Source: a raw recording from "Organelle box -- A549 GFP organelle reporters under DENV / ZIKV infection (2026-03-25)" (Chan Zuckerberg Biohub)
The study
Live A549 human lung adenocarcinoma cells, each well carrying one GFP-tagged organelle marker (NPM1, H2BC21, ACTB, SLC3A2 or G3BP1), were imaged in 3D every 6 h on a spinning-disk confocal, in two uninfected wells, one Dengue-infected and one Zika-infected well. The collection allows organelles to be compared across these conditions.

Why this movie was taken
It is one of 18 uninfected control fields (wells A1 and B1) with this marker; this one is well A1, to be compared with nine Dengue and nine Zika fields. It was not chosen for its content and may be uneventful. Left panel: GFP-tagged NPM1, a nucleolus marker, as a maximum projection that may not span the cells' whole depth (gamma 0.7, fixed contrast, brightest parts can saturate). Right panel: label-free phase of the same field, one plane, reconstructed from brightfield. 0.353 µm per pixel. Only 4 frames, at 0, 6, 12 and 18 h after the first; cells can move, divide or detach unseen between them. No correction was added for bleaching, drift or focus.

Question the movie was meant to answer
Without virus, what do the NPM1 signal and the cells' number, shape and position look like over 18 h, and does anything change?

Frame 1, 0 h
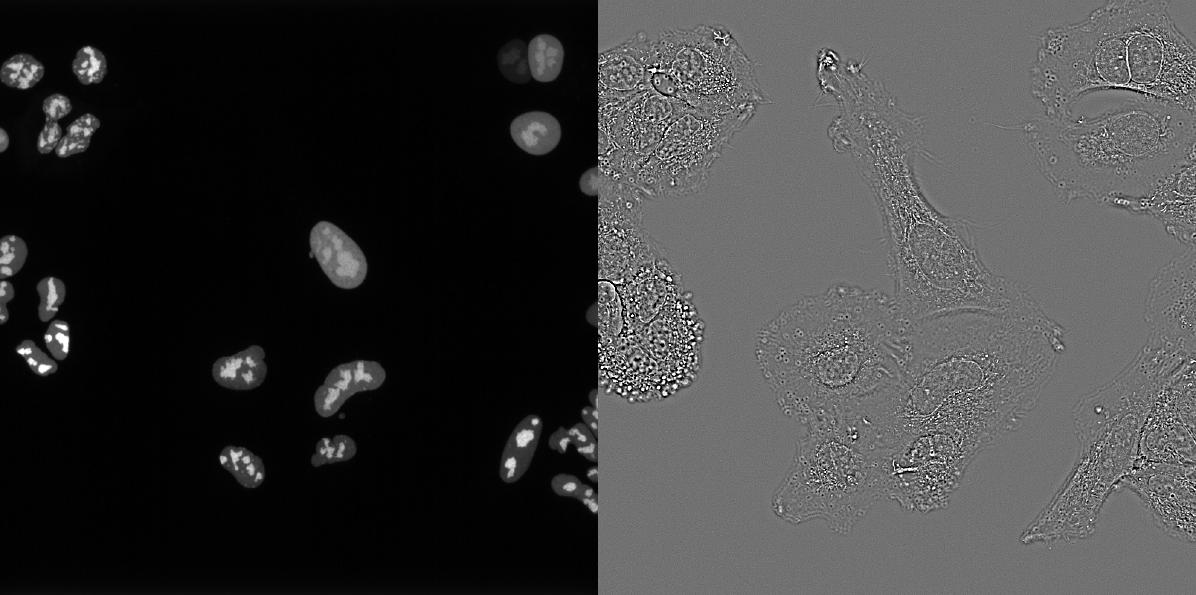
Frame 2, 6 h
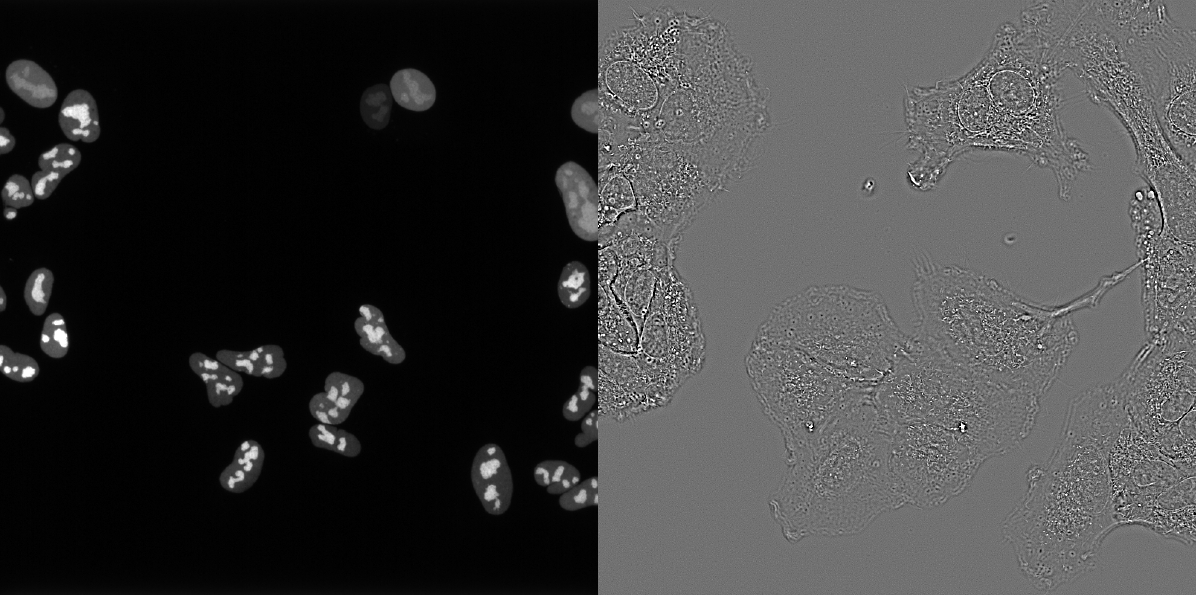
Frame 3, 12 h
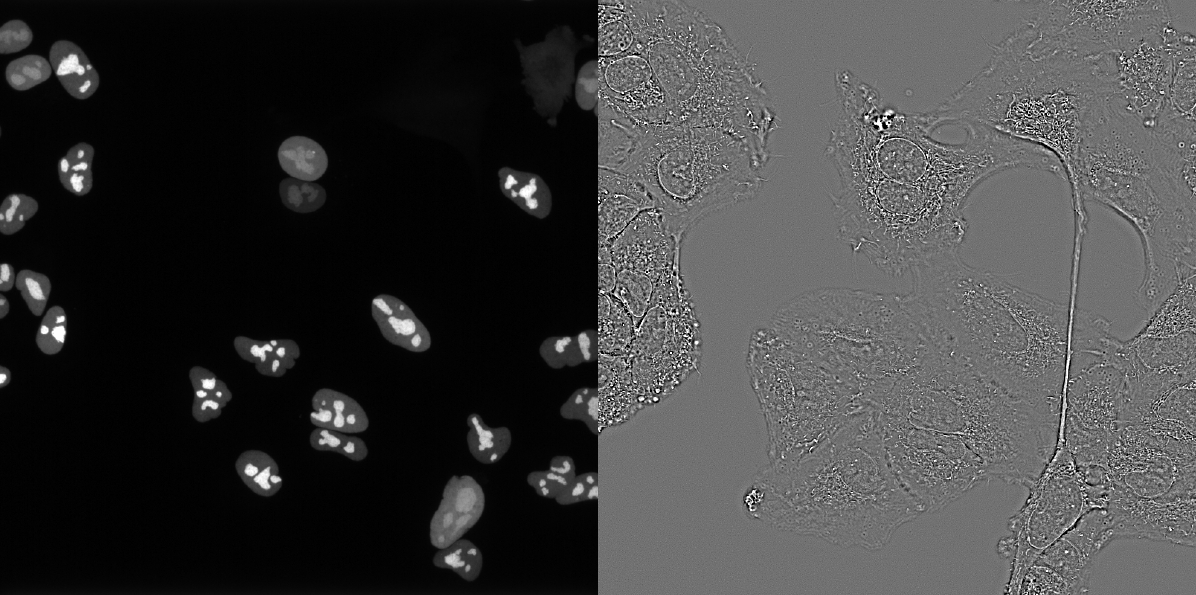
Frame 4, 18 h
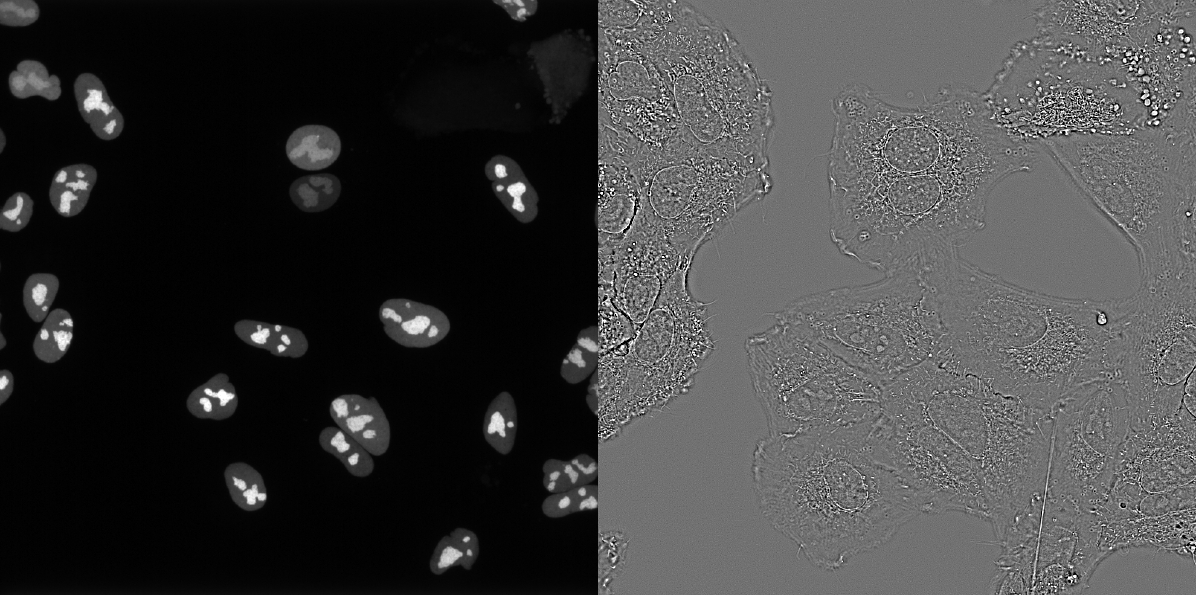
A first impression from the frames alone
Two nuclei in one outline begin with very different NPM1 levels, converge, then stop short of equality. Seen: the pair stays together for 18 h and lies in one clear outline from 6 h. My notes put the bright-to-dim ratio at about 5, 3.7, 2.8 and 2.7. Known: NPM1 shuttles between nucleus and cytoplasm, so nuclei sharing cytoplasm should exchange it. Inference: fusion of unequal expressers could explain the convergence, and the plateau suggests that something nucleus-specific (import capacity, ploidy, binding sites) sets a lasting difference. The plateau rests on a single interval.

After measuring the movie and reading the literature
Dim nucleus partly catches up its bright neighbour
In one pair of touching nuclei in an uninfected lung cancer culture, one nucleus began with about a fifth of the other's brightness in a tagged nucleolar protein and tripled its total signal in 18 hours, halving the inequality; whether the two share one cell, and whether the catching-up stopped, cannot be settled from this movie.

The tests that would decide this finding, a membrane stain, summed z-stacks and photobleaching, cannot be run on this movie. My own boundary test failed on cells that are plainly separate, so a shared cytoplasm is not shown.

What is seen is one pair of touching nuclei in one field, followed through 4 of 4 frames. One begins with far less GFP-NPM1. With display gamma undone and the bright nucleus's halo removed, the bright-to-dim mean ratio is 5.30, 3.92, 2.93, 2.82, so the first reader's numbers hold. Nucleoplasm and nucleolus converge together up to 12 h. The nuclei are unsaturated and equally sharp, and offsets or outline choice do not remove the trend. Among 80 other close-pair frames in six movies, none shows two ordinary interphase nuclei more than two-fold apart.

Whether convergence stops is undecided. Mean intensity nearly levels in the last interval and the nucleolar ratio rises slightly, 2.42 to 2.48. Summed signal, 6.90, 5.21, 4.13, 3.44, and the far halves of the nuclei, 4.91, 4.42, 3.10, 2.65, keep falling. Yet the nuclei may overlap at 12 h: filling the dim outline slows the fall, and 20% hidden area at that frame alone would bring the plateau back. The maximum projection could therefore have made or masked a plateau, though hardly the whole trend.

The bright nucleus does not empty into the dim one. Dim rises 3.2-fold and bright 1.6-fold, and the absolute gap widens. Seven followed nuclei of other pairs changed 0.97- to 1.44-fold over 12-18 h. The dim nucleus's absolute gain is ordinary; the pair's combined gain is larger than any single followed nucleus's, which a simple fusion of an expressing and a silent cell would not predict.

Fusion of unequal expressers leads at about 40%. At 0 h the contact line is darker than in 73 of 80 controls and granules are unusually one-sided; by 12 h both are ordinary. That is what fusion early in the movie would leave, but pressed nuclear envelopes and a polarised migrating cell would look alike. Two apposed cells, the dim one raising its own expression, stand at about 35%, and failed cytokinesis with one impaired nucleus at about 15%.

The record has no paper and does not mention the event. Exchange of a nuclear protein in shared cytoplasm is reported in fungal heterokaryons, NPM1 shuttling is established, and spontaneous fusion in cultured tumour cells is known. The convergence is real in one pair; its cause is untested.

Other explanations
1. Two closely apposed cells, the dim one raising its own expression: about 35%. For: no membrane marker; dark contact line at 0-6 h; the dim nucleus's absolute gain, about 94k, lies within the -16k to 144k of followed single nuclei; bright nucleus does not lose. Against: by eye one outline and one shared granule ring at 12-18 h; the contact line fades.
2. Binucleate cell after failed cytokinesis, one nucleus impaired and recovering: about 15%. For: a usual origin of binucleates (established knowledge). Against: in-plane areas differ only 1.2-1.3-fold, no such inequality in 80 control pair-frames, and one-sided granules are unexplained.
3. Artefact of projection, focus, bleaching or display for the whole trend: about 5%. Against: focus, saturation, offset and outline tests. Projection remains a live cause for the last-interval result.
4. Lasting nucleus-specific limit (first reader): a possible addition to fusion, neither shown nor excluded.
The remaining 5% is for causes not listed.

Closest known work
Nearest opened: PMC6095493 (passages read), histone H1-GFP/RFP passing between nuclei in one compartment of Aspergillus heterokaryons, in some cases and not others, over hours. Same: a nuclear protein gained by a neighbouring nucleus. Differs: fungus, histone, verified fusion, two colours. Left as new, if fusion were proved: a timed NPM1 example in one human cell pair.
PMC11312075 (passages read): review, NPM1 shuttles between nucleus and cytoplasm; no binucleate time course in the passages read.
PMC10931070 (passages read): spontaneous cancer-stromal fusion, mostly two-nucleus hybrids; no nuclear exchange measured in the passages read.
PMC13663049 (passages read): spontaneous fusion of H2B-labelled breast epithelial cells; follows hybrid fate, not exchange.
PMC8339435 (abstract only): heterokaryon shuttling assay for a viral protein.
Classic NPM1/nucleolin heterokaryon work is a memory, not found or opened here.

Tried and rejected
Withdrawn: phase ridge beyond the contact as evidence for one cytoplasm; its positive control failed. Discarded: a check bright-nucleus values (mask took nucleoli only). Labelling fault in a check: its "84 controls" include the 4 target frames; corrected in a check to 80 controls and 4 target frames. Weakened: my earlier claim that the plateau is disproved; hidden area at 12 h can restore it. Rejected: saturation, offset, outline choice and unequal focus as causes of the trend; net loss from the bright nucleus. Uninformative: cytoplasmic GFP, about 1 unit above distant background and possibly halo. Several pair measurements in a check were mis-segmented or cut by the edge at some frames and are not used there. Five of the nine listed other movies were opened (the session limit).

